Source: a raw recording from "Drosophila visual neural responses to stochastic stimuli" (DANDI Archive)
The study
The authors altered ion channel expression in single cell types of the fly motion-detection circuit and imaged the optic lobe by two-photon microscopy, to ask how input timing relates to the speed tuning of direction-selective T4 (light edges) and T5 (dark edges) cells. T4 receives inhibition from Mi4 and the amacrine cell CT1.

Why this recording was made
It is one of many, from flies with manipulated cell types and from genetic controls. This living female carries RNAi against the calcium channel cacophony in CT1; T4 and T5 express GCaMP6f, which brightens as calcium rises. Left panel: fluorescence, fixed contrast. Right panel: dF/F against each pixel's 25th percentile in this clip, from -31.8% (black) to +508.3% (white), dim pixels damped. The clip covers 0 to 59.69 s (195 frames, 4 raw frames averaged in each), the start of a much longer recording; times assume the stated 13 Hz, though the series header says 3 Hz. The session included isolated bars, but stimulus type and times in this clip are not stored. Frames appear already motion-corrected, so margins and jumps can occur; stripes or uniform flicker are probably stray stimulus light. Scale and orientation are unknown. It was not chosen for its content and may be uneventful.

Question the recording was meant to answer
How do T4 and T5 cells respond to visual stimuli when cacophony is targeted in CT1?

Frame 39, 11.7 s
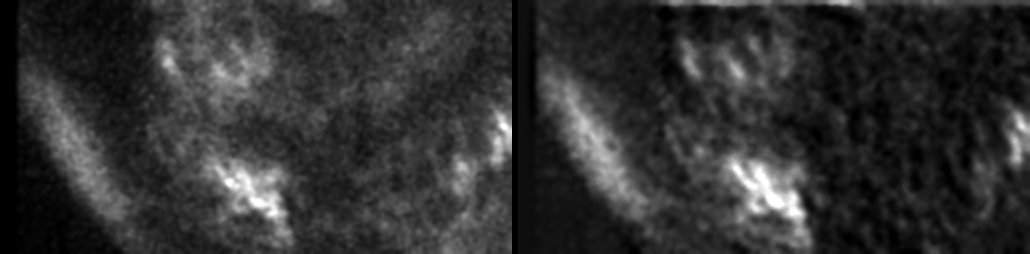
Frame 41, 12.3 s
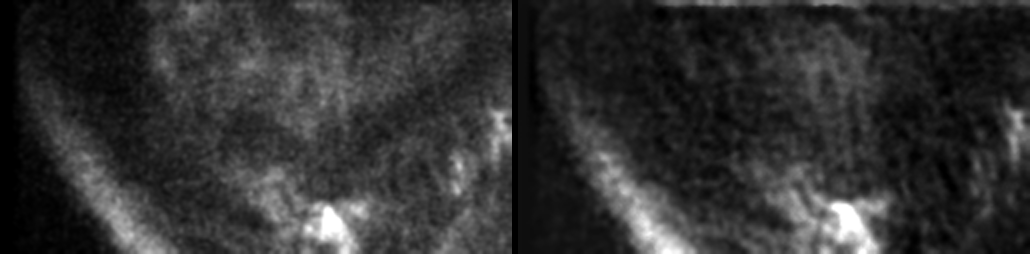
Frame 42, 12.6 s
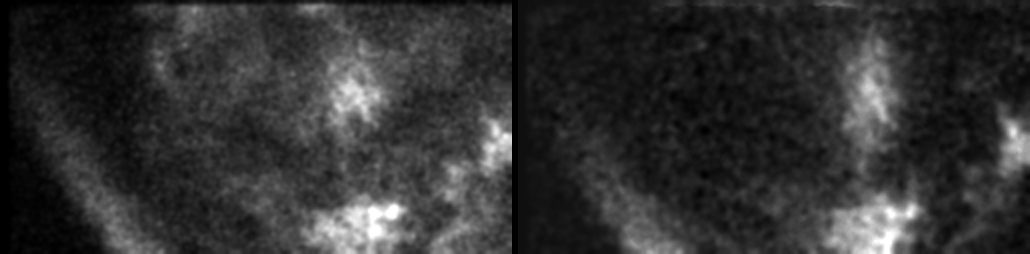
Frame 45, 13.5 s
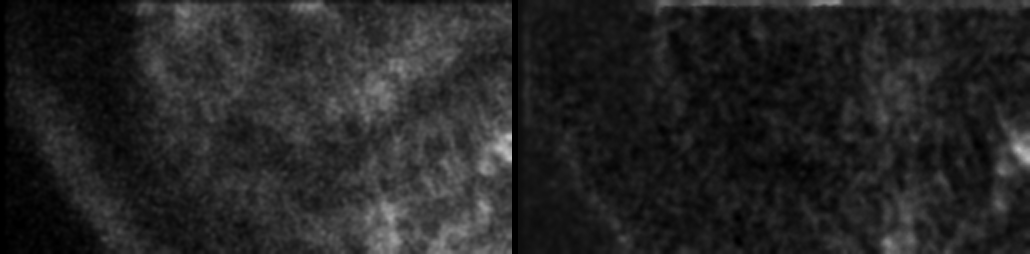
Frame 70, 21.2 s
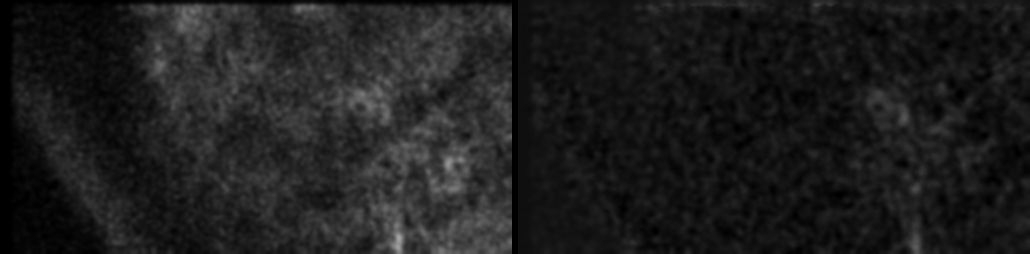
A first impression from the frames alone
Opposite-direction waves seem to run along offset deep strata while sharing the row and edge band. Seen: comparing contact sheets at similar distances from the tissue-edge band, the deep activity of the outward waves (11.7-12.6 s and 23.7 s) lies farther from the upper row than that of the return waves (34.5-35.1 s and 47.1-47.7 s). The gap looks like roughly a tenth of the field height, an estimate by eye. The near-end row arbors and the edge band light up at about the same places in waves 1 and 3. Known: T4/T5 dendrites of all preferred directions are intermingled in medulla layer 10 and lobula layer 1, whereas their axon terminals are sorted by direction into lobula plate layers. Inference: the deep clusters could be terminals in two oppositely tuned layers, and the band and perhaps the row mixed-direction dendrites. This would explain the reversal as a layer switch and would mean direction-sorted output survives in this knockdown fly. The notes left this layer question open.

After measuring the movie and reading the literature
Opposite motion directions light separate fly brain layers
In four of six flies, activity evoked by apparent motion one way sweeps along one thin sheet of nerve endings and the return sweep runs along a neighbouring sheet by every measure tried; in the other two flies this depends on the measure, and the arrangement itself is textbook knowledge.

T4 and T5 cells report motion. Each has four subtypes, and each subtype sends terminals to one of four stacked lobula plate layers according to preferred direction (established). The first reader saw outward and returning waves of calcium activity at different depths and guessed that two layers take turns. The core of that holds in this movie, and it is textbook biology.

First, what could not be tested. There is no stimulus log or layer marker, each condition appears once, and both outward sweeps precede both return sweeps.

Seen. Two waves cross the deep zone left to right (frames 37-45, 76-84) and two right to left (111-119, 150-158). Outward activity lies 21 and 19 px deeper than return activity, about 15-17% of the field and more than the reader's tenth; waves of the same direction differ by -0.5 and -2.5 px. The offset stays at 18.0 and 17.4 px without registration, and at 16 to 21 px under three projections with the depth axis fitted on the other wave pair. Pixel preferences agree between pairs (rho 0.76, null 0.43), less with mean projection (0.48).

Repeats. The offset is robust in 4 of 6 flies: all three CT1 RNAi flies and one control. In two controls, rec_15982691 and rec_15983025, it appears with peak projection but vanishes or reverses in at least one wave pair with mean projection. Both had many shifted frames. So the controls show that knockdown is not needed for layering, but they do not support a quantitative comparison. Small same-direction offsets, up to 5 px, also occur in four other flies.

A second axis was missed. The edge band brightens in waves 1 and 3 (1.44, 2.01) and not in 2 and 4. That silence holds in 4 of 6 flies; in the other two the left edge responds less but not zero. Within waves 1 and 3 the band shows no depth shift (0.35 px).

Inferred. The deep tracks are lobula plate layers 1 and 2; the band is T4 dendrites; waves 1 and 3 are light edges, 2 and 4 dark edges.

Not supported. The upper row as mixed-direction dendrites is untested: it carries waves both ways, but its pixels are not direction-neutral, and its amplitude ratios do not separate dendrites from terminals.

Literature. Direction-sorted layers, with light and dark edges, are published by calcium imaging (PMC5582866; also PMC8769539, PMC5047565). The source paper could not be opened. The finding is real in this movie and ordinary, so it is scored low.

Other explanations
1. Motion or focus shift between waves: in the main movie excluded for in-plane motion (unregistered 18.0/17.4 px; same-direction controls near zero; band offset 0.35 px). Slow focus change cannot be measured in one plane. Under 3% in main; plausible contributor in the two fragile controls.
2. Sweeps at different stimulus height within one layer: unlikely given strata seen at rest, not excludable without the log. About 3%.
3. Light/dark segregation: not the main cause, since same-direction waves overlap in main. But small same-direction offsets exclude zero in 4 of 6 flies for waves 3 vs 4: +4.8 (rec_15983074), -2.8 (rec_15982691), -4.9 (rec_15982766), -3.6 px (rec_15983025). These are smaller than the direction offsets and unexplained.
4. Adaptation or time: outward sweeps both precede return sweeps, so order and direction are confounded. Run-down would lower amplitude, not relocate it. About 2-3%.
5. Knockdown effect: the offset is robust in 1 control (Mi1 driver), so knockdown is not needed for it. The two more direct controls are fragile, so no quantitative comparison is made.

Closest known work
Nearest: PMC5582866 (opened): T4/T5 project to four lobula plate layers (1 front-to-back, 2 back-to-front, 3 up, 4 down; citing Maisak et al. 2013), with pixelwise tuning maps by layer and ON and OFF edges. Same: opposite directions in adjacent layers. Differs: known stimuli, no CT1 knockdown. Left as new: only that the arrangement is seen in 3 flies labelled CT1 cacophony RNAi.
PMC8769539 (opened): 3537 T4/T5 units; layers A and B oppositely tuned, finer subtypes.
PMC5047565 (opened): each cardinal direction activates its own sublayer of T4/T5 terminals; gratings.
PMC7069908 (opened): review, same layer scheme.
PMC13211874 (opened): direction selectivity by layer with C2/C3 blocked; different cells.
PMC8371135 (opened): CT1 carries ON information to T5; passages read do not map layers.
No passage read shows a layer map with cacophony RNAi in CT1.

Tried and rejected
In-plane motion as cause in the main movie: rejected. Polarity as main cause: rejected, with small residual offsets reported under rivals. Hand-drawn zone or circular depth axis: cross-fitting the axis on the other wave pair keeps the offset in 4 of 6 flies; the zone outline itself stayed hand-drawn.
Projection: peak, peak over rest and mean over rest agree in 4 of 6; rec_15982691 and rec_15983025 fail mean over rest. Four raw frames are averaged per frame, which blurs time by about 0.3 s but cannot by itself move activity in depth; peak projection inflates the absolute direction index; the clip is the first minute only.
Withdrawn: my earlier argument that the upper row cannot be T5 dendrites because it is weak in waves 2 and 4; the ratio is lower than the deep zone's in one pair (0.32 vs 0.56) and equal in the other (0.32 vs 0.33). Vertical-motion layers 3/4 for the row: inconclusive; map correlation 0.36 in main, 0.51 in rec_15983074. Weak index agreement in rec_15983025: rho 0.47 against null 0.42.

